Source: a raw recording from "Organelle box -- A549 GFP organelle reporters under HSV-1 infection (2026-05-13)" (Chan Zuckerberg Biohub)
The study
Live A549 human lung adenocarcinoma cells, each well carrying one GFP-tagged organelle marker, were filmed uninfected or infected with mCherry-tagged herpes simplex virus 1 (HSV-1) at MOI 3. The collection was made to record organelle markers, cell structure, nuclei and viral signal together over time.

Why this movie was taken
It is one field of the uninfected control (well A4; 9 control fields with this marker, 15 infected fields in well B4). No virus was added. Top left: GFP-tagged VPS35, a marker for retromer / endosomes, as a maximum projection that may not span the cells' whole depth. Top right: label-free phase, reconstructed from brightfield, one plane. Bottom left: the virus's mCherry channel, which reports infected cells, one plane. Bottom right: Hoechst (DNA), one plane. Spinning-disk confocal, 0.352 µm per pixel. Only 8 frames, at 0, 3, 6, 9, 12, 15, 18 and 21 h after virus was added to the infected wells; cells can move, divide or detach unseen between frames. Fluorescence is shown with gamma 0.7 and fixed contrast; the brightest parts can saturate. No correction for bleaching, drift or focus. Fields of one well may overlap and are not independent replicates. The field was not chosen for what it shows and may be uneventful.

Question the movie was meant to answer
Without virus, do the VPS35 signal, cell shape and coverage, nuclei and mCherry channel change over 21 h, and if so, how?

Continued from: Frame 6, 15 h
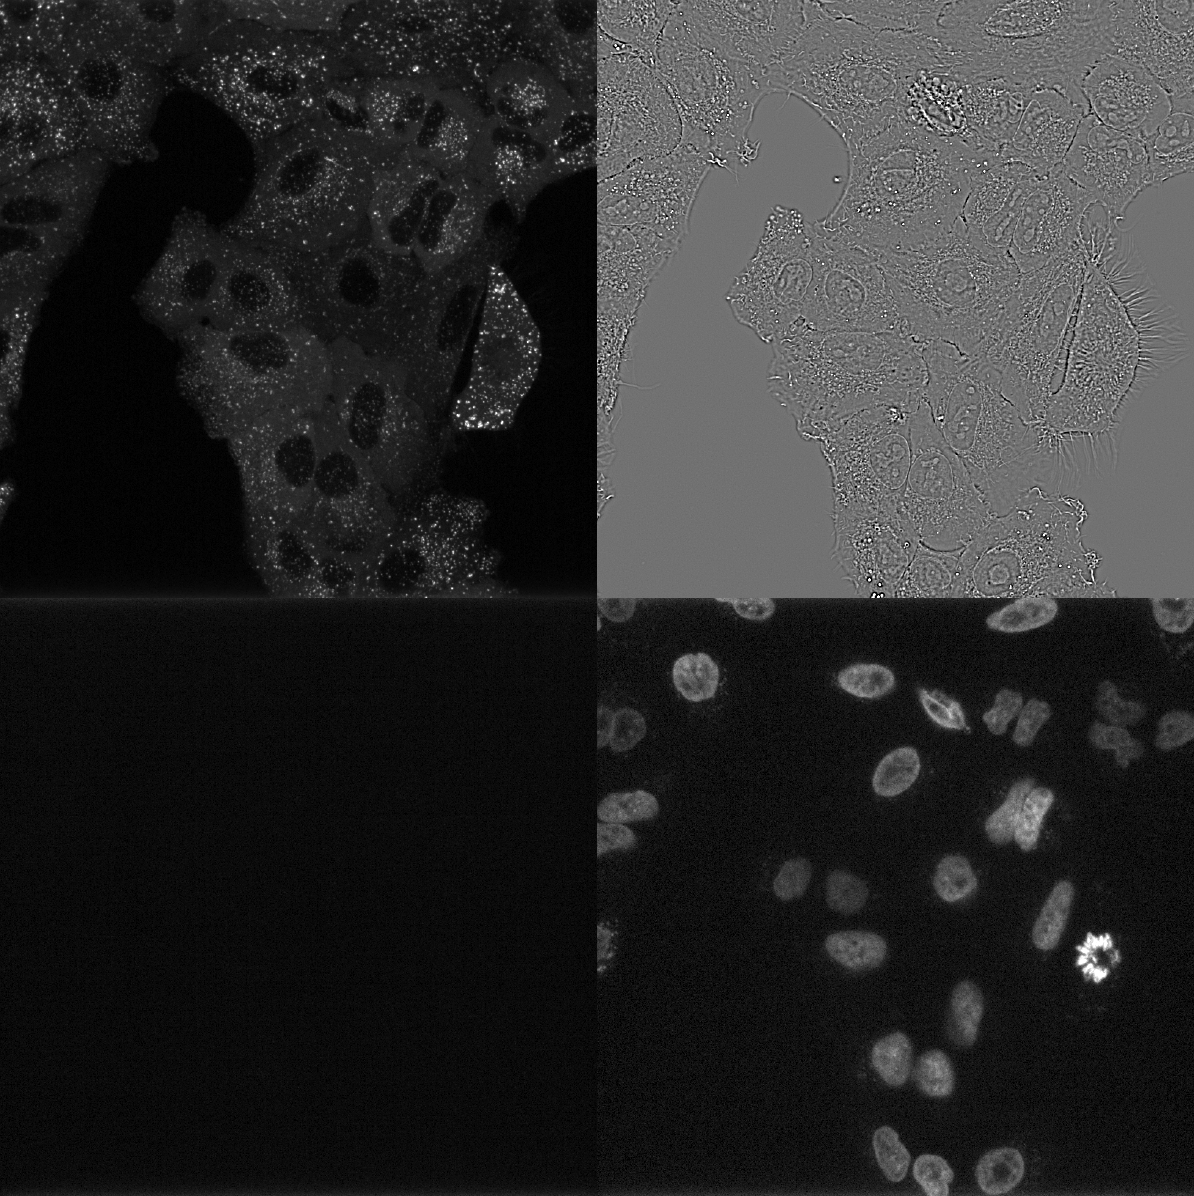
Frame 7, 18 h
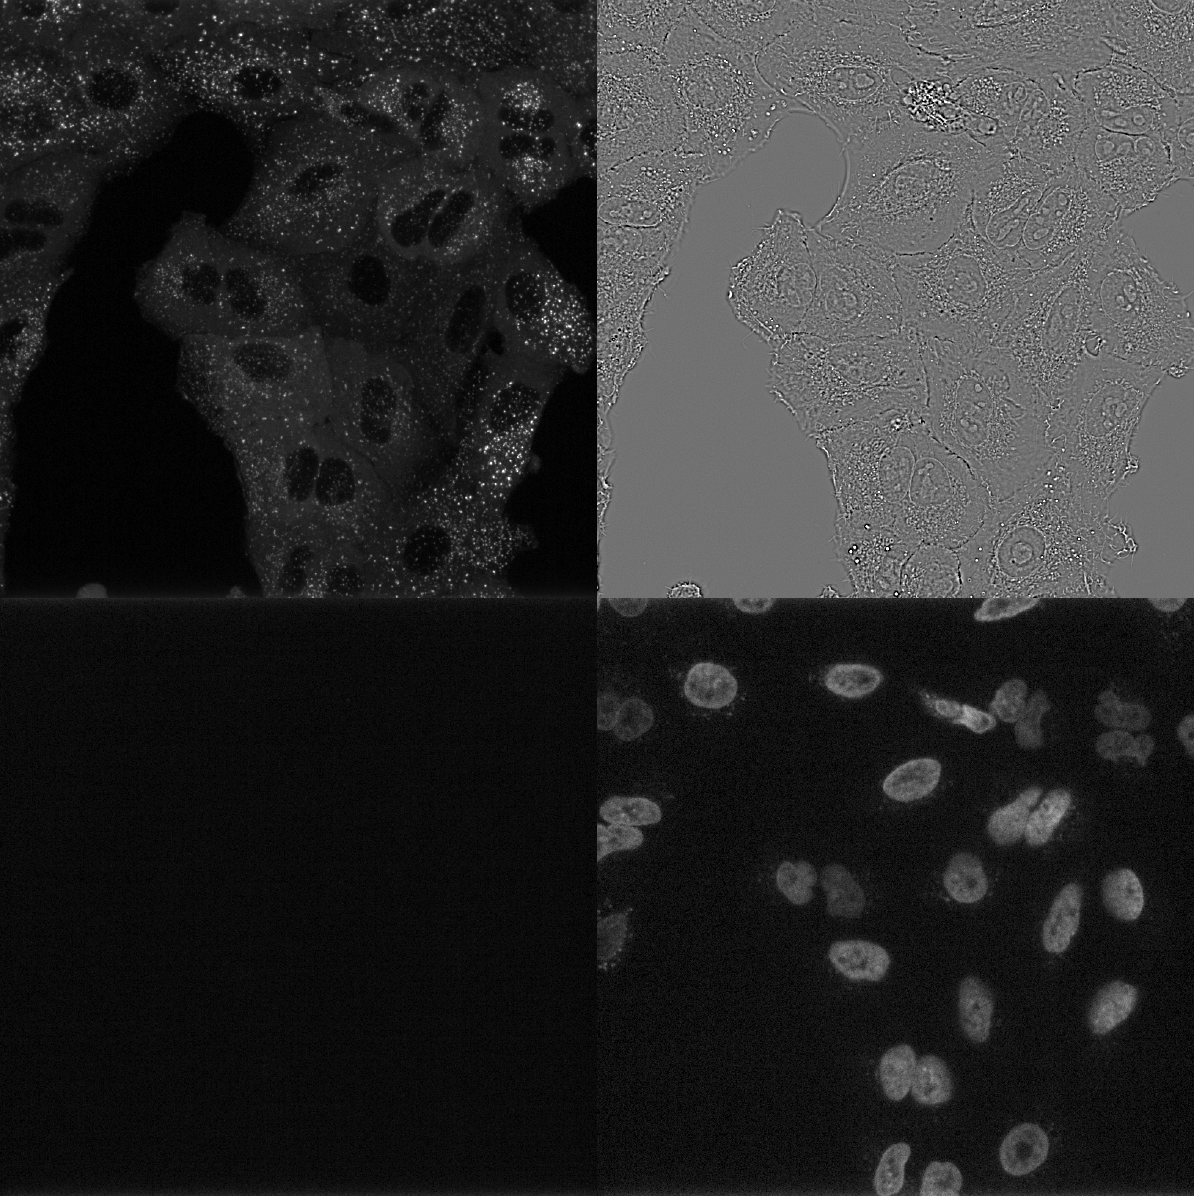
The dividing cell at the island's right edge has completed mitosis: its condensed chromosomes are gone, replaced by two smooth oval nuclei in separate cells with visible nucleoli. VPS35 haze is again excluded from both, consistent with rebuilt nuclear envelopes. The daughters have flattened over much of the ground once held by the retraction fibres, probably by renewed adhesion and actin-driven spreading; in other cultured cells, daughters respread along these fibres into the mother's footprint [PMC7614879]. Both inherited retromer puncta, which gather to one side of each nucleus, perhaps because endosomes cluster around a repositioned centrosome. The puncta remain bright in these flat cells, so thickness alone no longer explains their brightness at 15 h.

The left group's small protrusion has withdrawn, but the margin bridging the gap's upper end has advanced by about 7 µm, so the gap as a whole shrank by roughly 6%. The granular cell's nucleus is pinched into two bright-rimmed parts again, favouring recurrent squeezing, though degeneration remains possible. The daughters that appeared by 15 h near the upper right edge keep lobed nuclei, so the lobing lasts into interphase and may reflect irregular nuclear reassembly. The older upper-right pair is unchanged, and mCherry stays dark.

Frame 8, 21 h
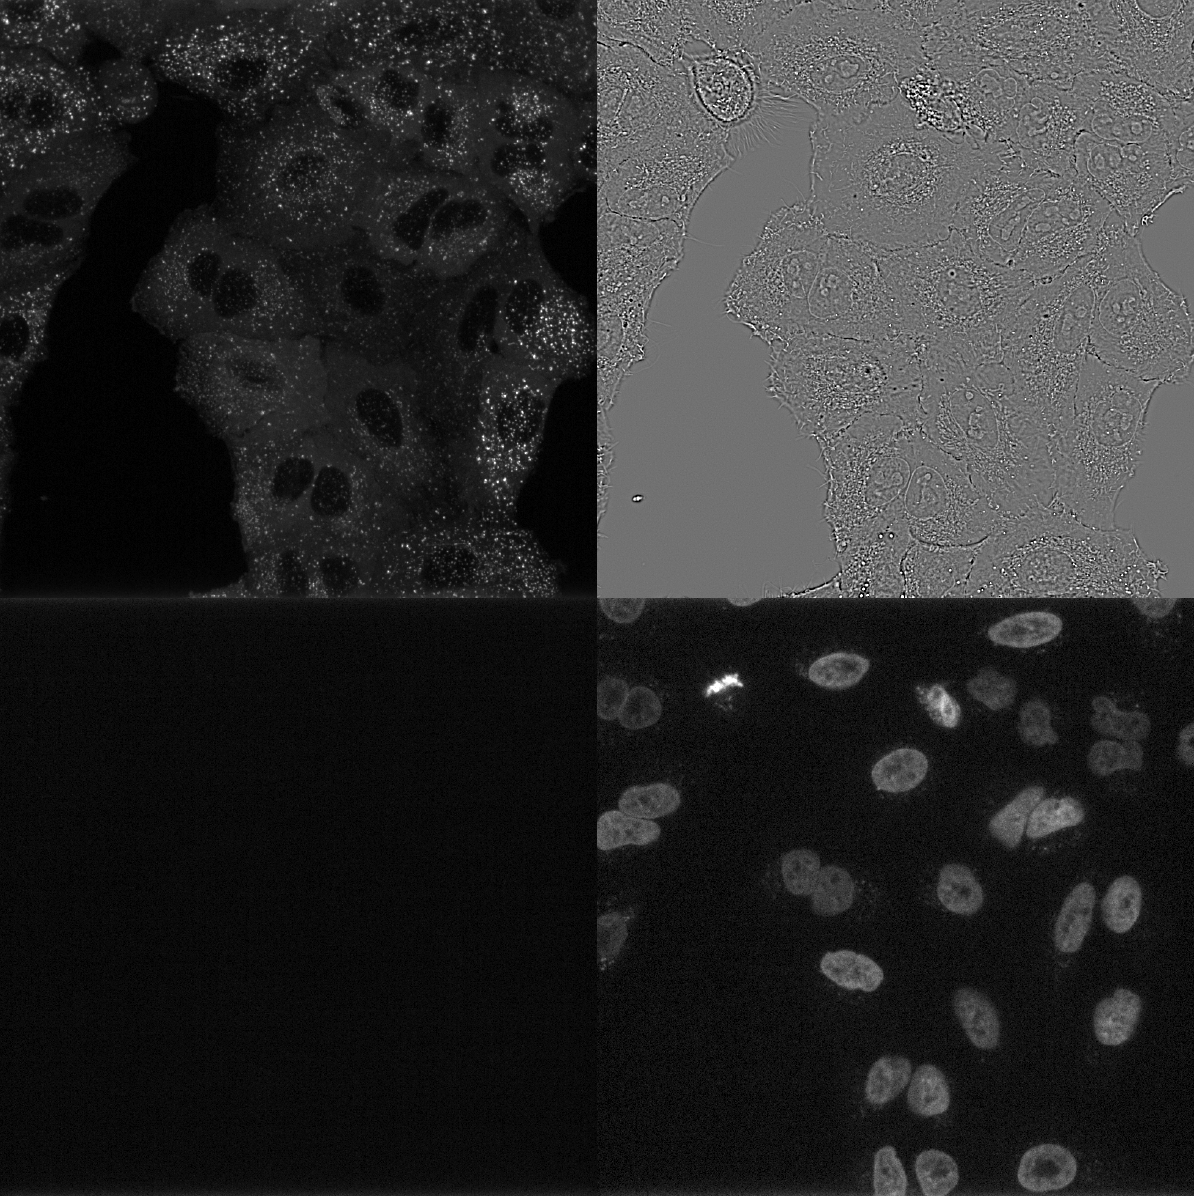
Another uninfected cell has entered mitosis, beside the upper gap in the left group. Its smooth, round nucleus of 18 h is now a narrow, intensely Hoechst-bright bar, a metaphase plate seen nearly edge-on. The cell has rounded, probably through cortical actomyosin tension, and its fan of retraction fibres shows where it had spread. That withdrawal pulls back the margin bridging the gap by about 10 µm, so gap shape here follows division as well as migration. VPS35 haze fills the rounded cell, which keeps about twenty distinct puncta. They are dimmer than those of the 15 h mitosis but no sparser for the cell's smaller projected area than before rounding, so endosomal retromer persists in this mitosis too.

The earlier right-edge daughters stay flat and punctate; puncta now also surround the lower one's nucleus, while the upper one keeps its one-sided cluster. The granular cell's nucleus is again one folded, bright body, still compatible with squeezing or degeneration.

Over 21 h, covered area rises from about 58% to 76% and visible nuclei from 22 to about 31. VPS35 brightness per covered area falls by about a fifth while the field total barely changes, which fits cells spreading thinner, although bleaching is uncorrected. Nuclear Hoechst fades by over a third, and faint Hoechst spots that do not track VPS35 puncta appear around nuclei, perhaps dye in lysosomes or mitochondrial DNA. mCherry stays dark.

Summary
Retromer in these uninfected A549 cells is present both in the cytosol and on endosomal membranes. In other work Rab7a and SNX3 recruit it there to retrieve and recycle receptors [PMC6031384]. The movie shows both pools at every sampled time, as puncta over a diffuse haze, but not exchange between them or cargo sorting. Around this steady organisation, the cells migrate, exchange contacts and proliferate. One cell near the upper right probably divides by 3 h and one in the left group by 6 h. Two more probable divisions finish by 12 h and two by 15 h. At 15 h a right-edge cell is in prometaphase or end-on metaphase, and by 18 h two cells with rebuilt nuclei take its place. At 21 h another cell rounds with a metaphase plate. Meanwhile a compact cell retracts and is out of view by 12 h. VPS35 haze enters the former nuclear area in both mitoses and is excluded again in the right-edge daughters, while puncta persist. Endosomes therefore pass through division, and rounding and spreading repeatedly reshape the free margins.

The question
Partly answered. VPS35 keeps its pattern: its brightness per covered area falls by about a fifth and puncta density by about a tenth, but the field total is nearly constant, fitting cells that spread thinner. Two other control fields show similar dimming per area without loss of total signal. Covered area rises from about 58% to 76%, although margins retract locally in mitosis. Visible nuclei increase from 22 to about 31, through divisions plus probable entry from the edges. Nuclear Hoechst fades by over a third, so dim nuclei are not evidence of DNA loss. mCherry stays at background throughout; in one infected field shown the same way it appears by 9 h, and VPS35 brightness per covered area falls by about two-thirds by 21 h. Overlapping fields, 3 h sampling and uncorrected focus or bleaching limit these comparisons.

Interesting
1. The right-edge cell has bright VPS35 puncta from 0 h, and its daughters keep them at 18–21 h, while neighbours stay dimmer. This could be inherited tag expression or endosome load. The persistence is fairly certain; the cause is not. Lineage tracking with total VPS35 and an EEA1 or Rab7 marker would separate them.

2. The granular cell's nucleus alternates between pinched and single, folded forms (6–21 h) without visible fragmentation. Recurrent squeezing is plausible, degeneration possible; confidence is low to moderate. Imaging every few minutes in 3D with lamin and caspase reporters would test this.

3. Several probable sister pairs (3, 12 and 15 h) hold VPS35 puncta on the sides facing away from each other, and the 3, 6 and 15 h pairs have lobed nuclei while the right-edge daughters are smooth. Centrosomes gathering endosomes could explain the mirror image; irregular nuclear reassembly, an A549 trait or light damage with Hoechst could explain the lobing. The patterns are fairly certain, their causes not. A centrosome marker, fast H2B imaging and Hoechst-free, low-light controls would help.

